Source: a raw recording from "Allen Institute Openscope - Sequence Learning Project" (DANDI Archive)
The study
Head-fixed mice on a running wheel passively watch three 2 s greyscale natural movie clips (A, B, C) while two-photon microscopy images several visual cortical areas, before, during and after training on the fixed order A-B-C. The collection was made to ask whether cortical neurons come to predict a learned sequence, and whether this is common to several areas.

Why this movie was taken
One recording of many, not chosen for what it shows. Awake male mouse 690567 (141 days, Cux2-CreERT2;Camk2a-tTA;Ai93), first training session on record, 57 min in: random order after 500 A-B-C repeats. Primary visual cortex, 157 µm deep. GCaMP6f in upper-layer excitatory neurons brightens when a cell fires. Left: fluorescence. Right: same field as dF/F against each pixel's median in this clip, black 0% to white +32%; flickering speckle is noise. 142 frames, 0-59.32 s, about 0.42 s apart, 4 raw frames averaged each; 1.21 µm pixels; smoothed, motion-corrected. Onsets (s): C -1.2, B 0.8, B 2.8, C 4.8, A 6.8, B 8.8, C 10.8, B 12.8, A 14.8, A 16.8, C 18.8, B 20.8, grey 22.8, A 24.8, A 26.8, A 28.8, B 30.8, A 32.8, C 34.8, B 36.8, A 38.8, C 40.8, C 42.8, B 44.8, C 46.8, B 48.8, B 50.9, grey 52.9, C 54.9, A 56.9, A 58.9. Running (cm/s, 3 s means): 36 26 33 0 0 0 0 0 0 30 33 23 40 38 6 0 5 37 40 40.

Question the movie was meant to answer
Which cells, if any, change fluorescence, when, and is there any relation to clip, grey screen or running?

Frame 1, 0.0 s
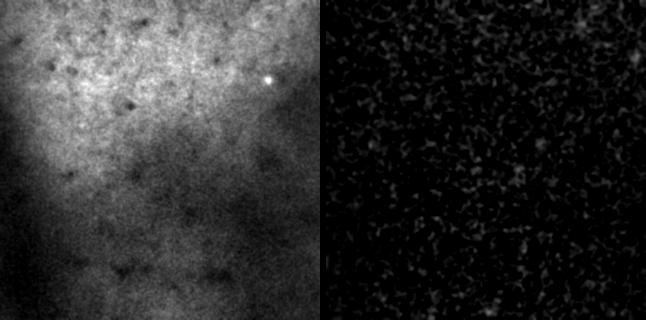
The tissue is layer 2/3 of primary visual cortex, where Cux2-lineage excitatory neurons carry GCaMP6f. Spikes open voltage-gated calcium channels, calcium binds the sensor, and fluorescence rises within tens to hundreds of milliseconds, then decays over roughly a second, so brief bursts should span only a few of these averaged frames. These neurons combine thalamic drive relayed through layer 4 with local recurrent input, inhibition and feedback from higher areas. In other work, running also changes their gain through neuromodulatory and inhibitory circuits. After 500 A-B-C repeats, random order tests whether responses follow the clip itself, its learned predecessor, or the animal's state.

At this moment the mouse is running fast (about 36 cm/s) and clip C has been on for 1.2 s, yet no cell stands out as strongly active. The dF/F map holds mostly speckle, with a few faint, roughly soma-sized patches that could be weak activity or noise. Baseline fluorescence is mostly diffuse neuropil, the mesh of labelled dendrites and axons; the small dark holes are probably vessels or unlabelled cell bodies. The dimmer tissue is probably shadowed by overlying vessels or less well labelled, not less active. One compact bright body is probably a sensor-filled cell, but its steady brightness alone does not show firing.

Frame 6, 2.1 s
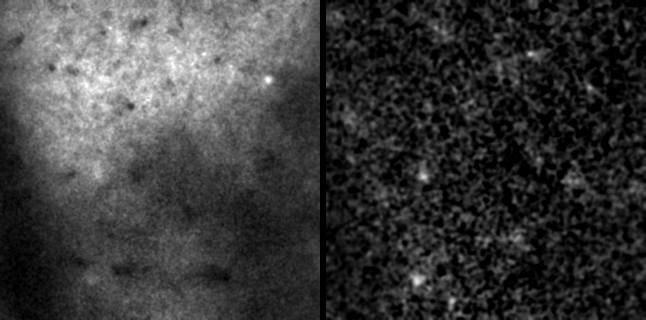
Layer 2/3 is firing sparsely and in turn: single excitatory neurons light up briefly while most of their neighbours stay quiet. Late in clip C, at 0.4 s, two widely separated cells brighten, then fade within about one frame, as expected for short bursts with GCaMP6f. At 0.8 s a third cell, within the brightest neuropil, flares and has lost about half its signal by 1.3 s. That frame falls at the switch to clip B, so visual delay and sensor rise make the end of C or ongoing activity likelier causes than B itself.

Within B, a cell at the field's lower edge brightens at 1.7 s, and two more rise moderately by 2.1 s, one beside or overlapping a cell active at 0.4 s. The whole field also rises at 2.1 s, to nearly 4% above its median in bright and dim tissue alike, so axons and dendrites of the neuropil are probably receiving more input. Different cells firing at different moments fits selectivity for clip features, but one presentation cannot separate this from spontaneous or running-related firing.

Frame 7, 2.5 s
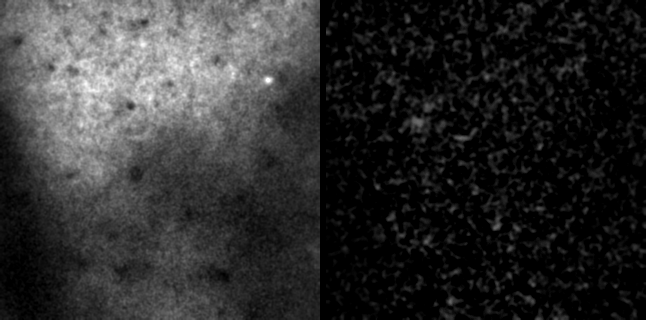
The two neurons that rose late in clip B lose nearly all their extra signal by 2.5 s, while the field as a whole drops from nearly 4% above the clip median to about the median. Neurons ending a short burst would dim like this, since GCaMP6f can lose most of its signal in 0.4 s, but decay in a few cells cannot dim everything around them. The neuropil, the mesh of labelled axons and dendrites, therefore probably lost input as well, through weaker drive from this part of the clip or through shared inhibition.

The mouse is running fast, so axial brain motion has to be considered, but the dark outlines of vessels and unlabelled cells keep their contrast across the drop, which gives no sign of a focus change. A faint patch in the brighter neuropil could be a weakly active cell, but is hardly above noise. Clip B is still playing, 1.7 s in, so no clip switch explains the drop.

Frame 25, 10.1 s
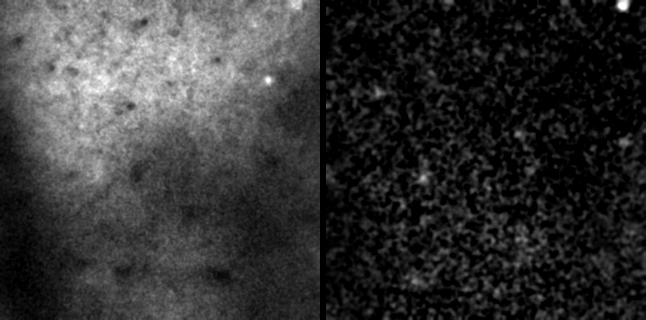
Layer 2/3 keeps firing sparsely, and some neurons begin to recur at set points of a clip. The lower-edge cell of 1.7 s is active again 0.6–1.0 s into the next B (3.4–3.8 s), in the same place, though only weakly 0.9 s into the third B (9.7 s). The bright-neuropil cell that flared as the first C ended (0.8 s) flares again 1.9 s into the next C (6.7 s). These are candidate clip responses.

Others appear once so far. An upper cell starts late in B (4.6 s) and is still bright just after the switch to C, so C did not start it. A lateral-margin cell fires 0.8 s into A (7.6 s), and an upper-edge cell at the A-to-B switch (8.8 s), as a ring, because GCaMP6f fills cytoplasm around an unlabelled nucleus. A corner cell is very bright 0.9–1.3 s into B (9.7–10.1 s).

The field as a whole has risen 2–4% at a similar phase of all three Bs (2.1, 4.2 and 9.7–10.1 s). Running stopped around the third, so B-timed neuropil input explains these rises better than the animal's state.

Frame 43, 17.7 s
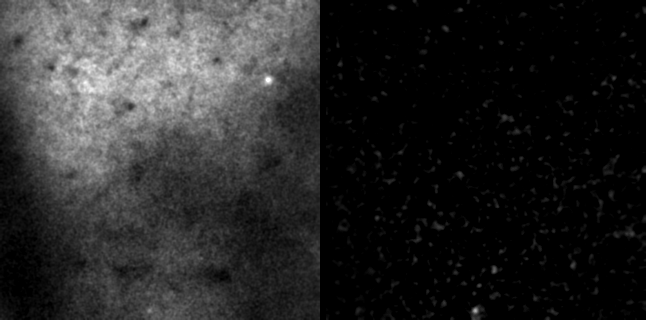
Layer 2/3 stays sparsely active while the mouse stands still, and one neuron keeps returning without respecting the clip. The corner cell that was bright in B at 9.7–10.1 s fires through the middle of clip C (11.4–12.2 s), then strongly again 0.7–1.5 s into the next B (13.5–14.3 s), and is quiet in A. It is therefore driven by features of both B and C, or by the resting state, since it was not evident in the Bs seen during running.

Another neuron fires 0.6–1.0 s into C (11.4–11.8 s) and returns faintly at 12.6 s, together with the cell that fires as C ends. An upper-edge cell flares 1.2–1.6 s into A (16.0–16.4 s); it is a different cell from the one at the A-to-B switch (8.8 s). A lower-edge cell fires modestly 0.8–0.9 s into two As (15.6, 17.7 s); it lies apart from the lower-edge B candidate, whose selectivity is untouched.

The field dims by about 3% at 15.6 and 17.7 s, 0.8–0.9 s into A, and to a lesser degree did so at 7.6 s. Clip-timed withdrawal of neuropil input is a likelier cause than the animal's state, though a similar dip at 13.0 s fell at the start of B.

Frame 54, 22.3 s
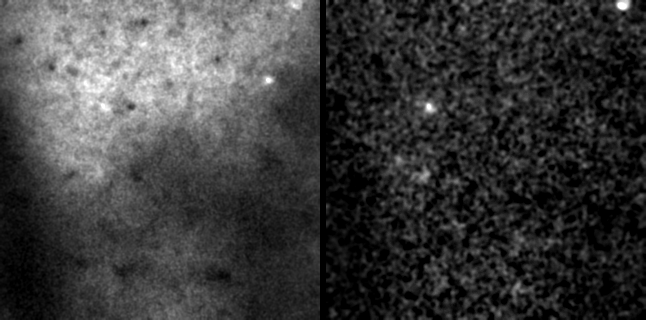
Layer 2/3 still fires in brief, changing sets of neurons while the mouse stands still, and several now recur at fixed points of a clip. The upper-edge cell of 16.0–16.4 s fires again 1.3 s into the next A (18.1 s), with a close neighbour at 18.5 s, so it becomes a strong late-A candidate. Two bright-neuropil cells fire 0.6 s into C (19.4 s); one is the cell that fired 0.6 s into the previous C. Both places light faintly again at 20.6 s, 1.8 s into C, repeating the faint return at 12.6 s, so a second clip-timed episode is likely.

The corner cell glows weakly in C (20.2 s) and is strong 1.5 s into B (22.3 s). It has now fired in three Bs with different predecessors, but also through the middle of an earlier C, so it is not strictly B-tuned.

At 22.3 s a soma beside a dark profile also fires; the same cell was active 1.4–1.5 s into two earlier Bs (4.2, 14.3 s), one during running. The field rises 4% at the same moment, as in most earlier Bs, which points to B-timed input to the neuropil.

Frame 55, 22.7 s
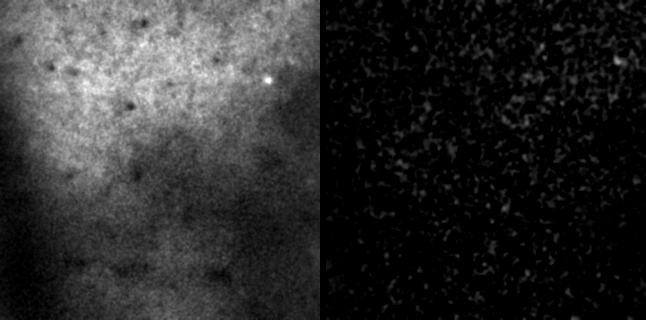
The two neurons active late in clip B lose essentially all their visible extra signal within one frame, just as the screen is due to turn grey, and the field as a whole falls from over 4% above the clip median to just below it, most in the dimmer tissue. Firing in both cells has probably stopped; in this field a strong transient typically keeps about a third of its signal after 0.4 s, and many keep less, so this loss is at the fast end but needs no other cause. The decay of two somata cannot dim everything around them, so the neuropil has probably lost input too.

The drop comes 1.9 s into B, as one did 1.7 s into B at 2.5 s, this time with the mouse still. Repetition at one phase of the clip, running or not, favours a B-timed withdrawal of input, or inhibition, over movement, and the dark profiles do not sharpen. Grey starts only around this frame, leaving no time for a visual effect. One faint patch near the upper lateral margin is too weak to call a response to grey.

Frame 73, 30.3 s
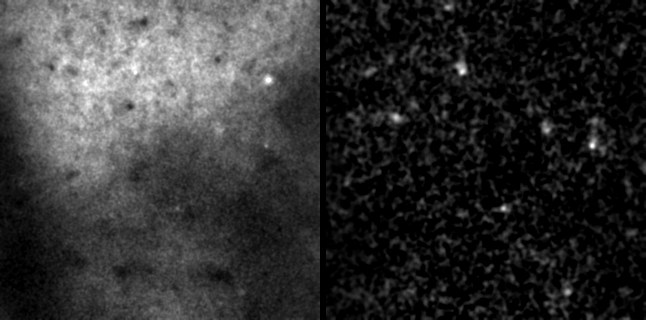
Layer 2/3 fires strongly in grey, then settles into a pattern that follows clip A. Late in grey, with the animal still, a neuron right beside the compact bright body flares at 24.4 s, by far the brightest event so far, together with a cell in the dimmer tissue; both are still up at 24.8 s, as GCaMP6f decay or further spiking would leave them. Cortex is thus active without a clip. A fainter cell in the bright neuropil rose 0.3 s into grey (23.1 s), early enough to be a response to the clip's disappearance.

The lateral-margin cell of 7.6 s then fires in all three As, 0.5–1.1 s in (25.7, 27.3–27.8, 29.4–29.9 s), the first of them while the mouse stands still. A lower-edge cell joins it in the first and third. This is strong evidence for an A response that does not need running. The late-A upper-edge cell returns in the second A (28.2 s) and weakly in the third (30.3 s), but is missing at 26.5 s.

Running resumes around the second or third A, and more separate neurons fire late in the third (30.3 s) than at that point of the first, consistent with the larger excitatory responses seen during running in other work (PMC5030095).

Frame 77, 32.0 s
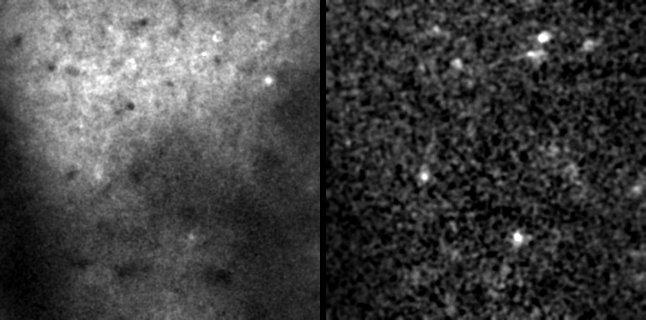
Layer 2/3 builds from near silence to strong firing in a new set of neurons over the first 1.2 s of clip B, while the mouse runs. The cells active late in A lose almost all their signal by 30.7 s. One neuron in the dimmer tissue is already active then and stays so at 31.1 s, too early for B to have started it, so it belongs to the end of A.

Another neuron rises at 31.6 s and brightens further at 32.0 s, joined by several others, including two close neighbours. One of the pair shows a ring-shaped soma; a thin process, probably a dendrite, lights up beside the other. The rising neuron and one of the dimmer-tissue cells were also active at 2.1 s, and the former at 10.1 s, each time 1.2–1.3 s into B, once with the mouse no longer running. That makes a response to this part of B likely.

The field climbs with them to nearly 6% above its median, the same B phase at which it rose before, probably through neuropil input. No corner cell is evident in this B, so that neuron does not follow B reliably, or responds only when the animal is still.

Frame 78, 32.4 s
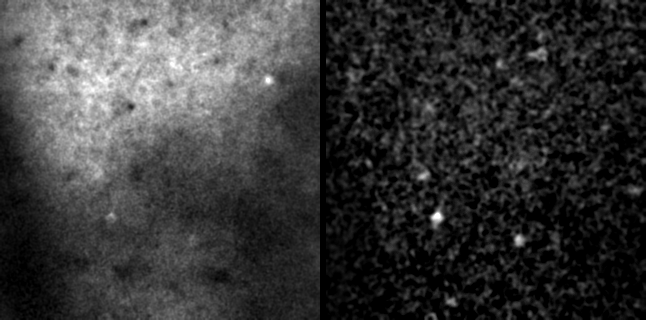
Layer 2/3 hands activity from one set of neurons to another late in clip B, 1.6 s in, while the mouse keeps running. Most cells that fired at 32.0 s are fading at different rates. The ring-shaped soma of the close pair has almost gone, whereas its neighbour and two cells in the dimmer tissue keep a residue, as expected if GCaMP6f is decaying after bursts.

One neuron in the dimmer tissue, quiet a frame ago, is now the brightest. It rises while the field around it dims, so it probably began firing. A weak rise also appears at the soma that was active 1.4–1.5 s into earlier Bs (4.2, 14.3, 22.3 s), supporting late-B tuning of that cell. A faint lower-edge ring is too weak to count.

The field rose then fell at similar phases of B around 2.1–2.5 and 22.3–22.7 s, running and still. A population input timed to B, sparing few neurites in the neuropil, is the simplest reading, although smaller dips occurred in other clips too.

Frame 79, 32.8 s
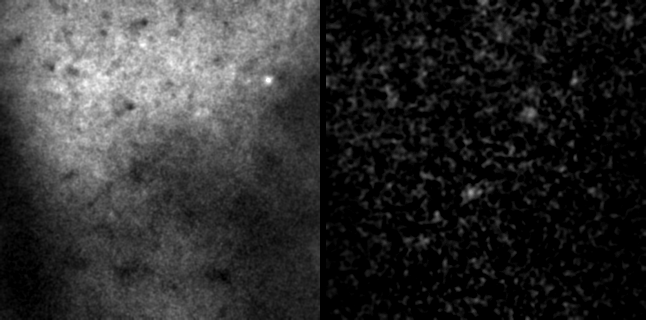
Layer 2/3 falls almost silent as clip B ends. The neuron that dominated a frame ago keeps only a faint remnant, and the close pair and the other fading cells have sunk into the flicker. A short burst followed by GCaMP6f decay can account for this in 0.4 s. The surrounding field settles back to about its median, completing the fall from its peak at 32.0 s, so the neuropil input that accompanied mid-B has probably ended too.

Two weaker patches appear where little stood out before: one at the lower edge of the bright neuropil, the other in the dimmer tissue. They rise against the general dimming, which favours modest firing. The dimmer-tissue cell was also active as two earlier Bs ended (2.9 and 4.6–5.0 s), so it is a candidate for tuning to the last part of B. Clip A starts only around this frame, too late to have driven either.

This is another field-wide fall late in B, which strengthens the case for input timed to the clip.

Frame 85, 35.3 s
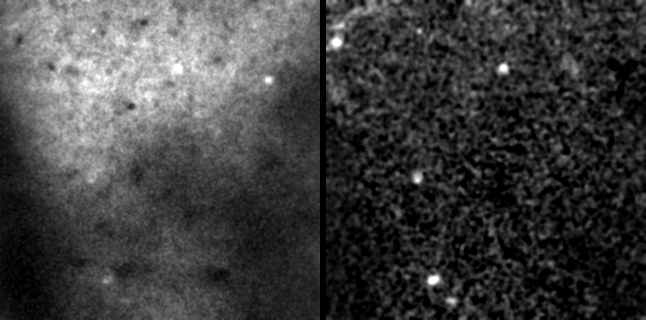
Layer 2/3 stays nearly quiet through most of clip A, then fires in two different sets of neurons around the A-to-C switch. At 33.7 s, 0.9 s into A, the lateral-margin cell and a lower-edge cell flare while the surrounding field is dim, then almost vanish by 34.1 s. The same two places lit together at 25.7 and 29.4–29.9 s in earlier As, so both are strong A candidates, active whether the mouse stands or runs.

At 34.9 s three cells near the upper edge are bright. C is only 0.1 s old, so the end of A drove them. Two of the three were also active at the A-to-B switch (8.8 s), which fits tuning to the last part of A whatever follows. They are distinct from the cell that fires 1.2–1.6 s into A. They are nearly lost by 35.3 s, a fast but possible GCaMP6f decay.

By then, 0.5 s into C, a cell in the upper corner opposite the earlier corner cell, one in the bright neuropil, a ring-shaped soma and two in the dimmer tissue are active. The cell that fired 0.6 s into C at 11.4 and 19.4 s, standing still, is not among them, so C recruits different cells this time. The field rises to 5% above its median with them, probably through neuropil input.

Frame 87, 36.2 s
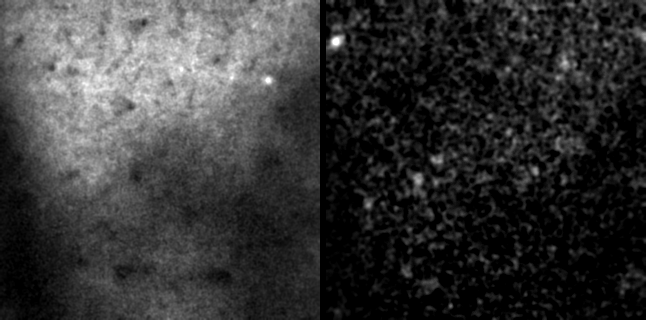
Layer 2/3 carries its early-C activity into mid-clip, then most of it collapses by 1.4 s into C, while the mouse keeps running. The neurons follow different courses. The ring-shaped soma strengthens sharply by 35.8 s, its sensor-filled cytoplasm outlining a dark nucleus, so it probably kept spiking. A second neuron beside the corner cell flares then too, while the bright-neuropil cell is already fading. One of the two dimmer-tissue cells holds its signal; its neighbour is lost.

By 36.2 s only the corner cell remains strong, which favours sustained or repeated firing there. The ring-shaped soma keeps about a quarter of its signal as a faint patch, as GCaMP6f decay would leave if firing simply stopped. The field as a whole also subsides, from 5% to about 2.5% above its median.

This corner cell lies at the opposite corner from the one that fired in B and C while the mouse stood still, so it is a separate neuron and says nothing about that cell's tuning. It is a new C candidate, seen so far in one C only. The collapse precedes B, so no clip switch caused it.

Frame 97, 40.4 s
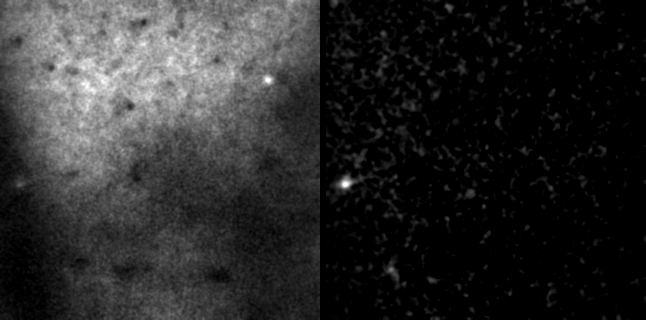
Layer 2/3 passes activity through several sets of neurons while the mouse runs fast, then falls almost silent late in clip A. The corner cell that was strong in C has faded by 37.0 s, 0.2 s into B, when two lower-edge neurons are bright, one ring-shaped. One of them persists at 37.4 s. B is barely old enough to have driven their onset, so late C is also possible.

By 1.5 s into B (38.3 s), scattered neurons fire in both bright and dimmer tissue. They include the late-B soma seen at 4.2, 14.3 and 22.3 s, and the dimmer-tissue cell that dominated 1.6 s into B at 32.4 s. At 39.1 s, 0.3 s into A, several upper-edge cells and one lower cell flare strongly; A onset or late B could have driven them. One upper cell stays bright at 39.5 s. A lower-edge neuron that was active early in B lights again 0.7 s into A; it is the one that fired at 0.8–1.1 s of several earlier As, so it mainly follows A.

At 40.4 s a neuron at the margin opposite the A candidate flares 1.6 s into A, where it was weakly active once before (8.4 s). The A candidate itself stays silent in this A, so it responds often but not always. Running alone does not explain the silence.

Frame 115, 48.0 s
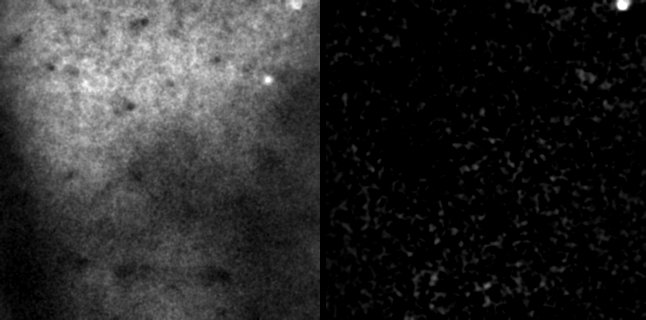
Layer 2/3 moves through several clip-timed sets of neurons, then near silence, then one strongly active cell, as the mouse slows and stops. At the A-to-C switch (40.8 s) an upper-edge neuron flares strongly and is still bright at 41.2 s; it did the same at two earlier ends of A (8.8, 34.9 s). At 41.7 s, 0.9 s into C, the upper-margin corner neuron and a lower cell brighten, the same two that were active 0.5–1.0 s into the previous C (35.3–35.8 s). That repetition favours responses to C, with the margin cell fading by 42.9 s.

At 42.9 s the bright-neuropil cell that fires as C ends is among three active, with the second C only 0.1 s old. At 43.3 s, 0.5 s into that C, the cell that fired 0.6 s into C at 11.4 and 19.4 s flares again.

Little stands out by 44.2 s, and B brings only weak, scattered patches (45.4 s), gone by 46.7 s. Slowing could reduce gain. From 47.5 to 48.0 s, 0.7–1.2 s into C, the corner neuron of the earlier resting period fires strongly against a dim field. It had fired in both B and C then, so it follows rest, or features of both clips, more than B alone.

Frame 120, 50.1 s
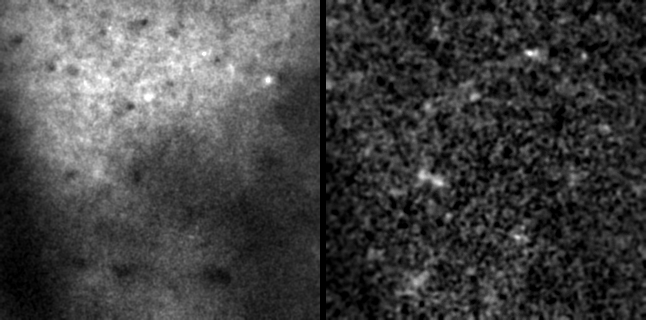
Layer 2/3 falls almost silent at the C-to-B switch, then recruits a new set of neurons by 1.3 s into B. The corner cell keeps firing strongly at 48.4 s, falls to a trace at 48.8 s, returns 0.8 s into B (49.6 s), and is lost again by 50.1 s. Two separate bouts of spiking, in C and then in B, fit its earlier firing in both clips and speak against B selectivity.

A lower neuron flares at 49.6 s and leaves a blurred residue at 50.1 s; it usually fired late in C (0.4, 12.2, 20.2 s). By 50.1 s a close pair, possibly one soma and its process, and an upper neuron are active while the whole field rises to nearly 6% above its median. Part of the close pair and the upper neuron lit 1.2–1.3 s into earlier Bs (2.1, 32.0 s). The field rose at 1.2–1.5 s of Bs at 2.1, 22.3 and 32.0 s too, with the mouse running or still, so B-timed input to the neuropil is now the best explanation. Running probably resumes around now, and a change of gain may add to it.

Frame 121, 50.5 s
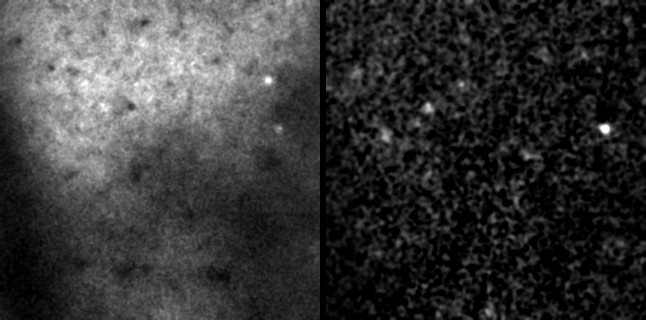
Layer 2/3 swaps one active set for another while its field-wide signal falls from about 6% to 3% above the clip median, 1.7 s into clip B. The close pair, the upper neuron and the lower one all sink into the flicker. Against this dimming, a neuron near the lateral margin, barely up a frame ago, flares brightly enough to show in the raw fluorescence. The same spot lit 1.4–1.5 s into two earlier Bs (4.2 and 38.3 s), so this is a neuron firing late in B rather than a chance event.

The late-B soma of the bright neuropil (4.2, 14.3, 22.3, 38.3 s) is active again beside it, making one of two weaker patches there. Neighbouring moments of the clip thus recruit different cells in a repeatable order.

The field's rise then fall repeats the timing seen at 2.1–2.5 s, 1.3 to 1.7 s into an earlier B, and the dark profiles keep their contrast, which supports clip-timed neuropil input over axial movement. The next B is still 0.4 s away, so no switch explains the change.

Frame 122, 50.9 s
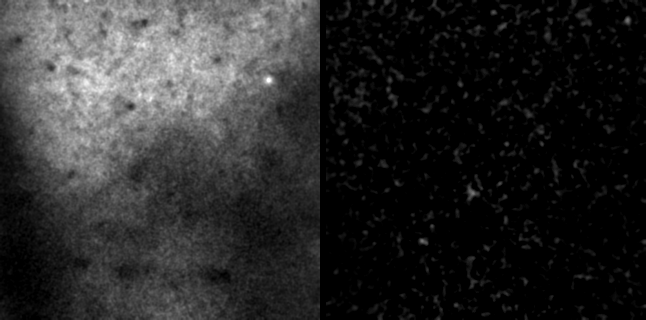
Layer 2/3 falls almost silent at the B-to-B switch, as its field-wide fluorescence drops to 1.6% below the clip median. The lateral-margin neuron that flared at 50.5 s disappears even from the raw fluorescence, and both bright-neuropil patches are lost. It keeps roughly a sixth of its signal, as it did one frame after firing at the same phase of B at 38.3 s, so a short burst that stopped and decayed is enough to explain it.

The fall completes a two-step decline that repeats 32.0–32.8 s, so input to the neuropil, or the balance of excitation and inhibition, again seems to follow the course of B. The new B has only just begun and cannot explain it.

One faint, irregular patch remains in the dimmer tissue. It is weak, but it lies where a neuron was active as four earlier Bs ended (2.9, 4.6, 32.8 and 38.7 s), so it is probably that cell firing at the end of B again.

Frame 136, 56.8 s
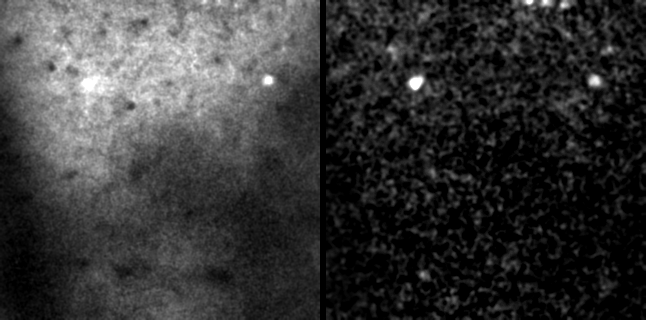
A layer 2/3 neuron fires strongly during the grey screen while the mouse runs: the compact bright body noted at the start. It shows almost no rise at 53.0–53.4 s, but by 53.9 s, 1.0 s into grey, its soma and several dendrites light up, and the whole visible arbor is brightest at 54.3 s. A focus shift would not readily light an arbor around one steady body, so a prolonged burst with dendritic calcium entry is likely. The dendrites have mostly faded by 54.7–55.1 s while the soma stays bright through most of clip C, as expected if thin processes clear calcium faster. It did not respond in the first grey period, when its neighbour fired (24.4 s), so one event cannot show tuning to grey. A bright-neuropil cell rises 0.5 s into grey (53.4 s), as it did 0.3 s into the first grey.

The dimmer-tissue cell that marks the end of B is active again at 53.0 s, just after B stopped.

Late in C, the lower cell of 0.4 and 12.2 s fires (56.4 s). The end-of-C bright-neuropil neuron and several upper-edge cells flare at 56.8 s as neuropil signal rises. Clip A has not begun.

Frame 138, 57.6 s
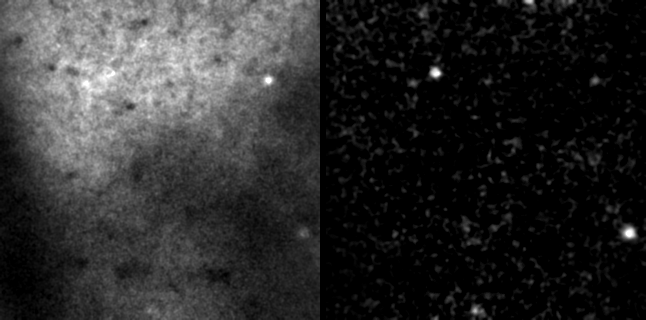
Layer 2/3 replaces its late-C active set with new neurons over the first 0.7 s of clip A, while the mouse runs fast. The bright-neuropil neuron fades stepwise and still leaves a faint residue in place at 57.6 s, as GCaMP6f decay predicts. A close neighbour then lights up, a second cell that was also active 0.6–0.8 s into earlier As (7.6, 29.4 s). The compact cell also loses most of its remaining signal. Two neurons, one at the field margin and one in the upper bright neuropil, flare 0.3 s into A and are gone a frame later. The margin cell fired 0.2–0.4 s into two other As (7.2, 29.0 s) and the upper one at 39.1 s, 0.3 s into A, after different predecessors, so A onset itself is the likely drive.

At 57.6 s the neuron at the opposite margin is bright even in raw fluorescence, with a weaker lower-edge cell. The same pair fired 0.6–1.1 s into A at 25.7, 29.4–29.9 and 33.7 s, so A tuning is now well supported for both. The field falls to just below its median at a phase of A at which it dipped before (7.6, 15.6, 17.7 s), which suggests a clip-timed loss of neuropil input.

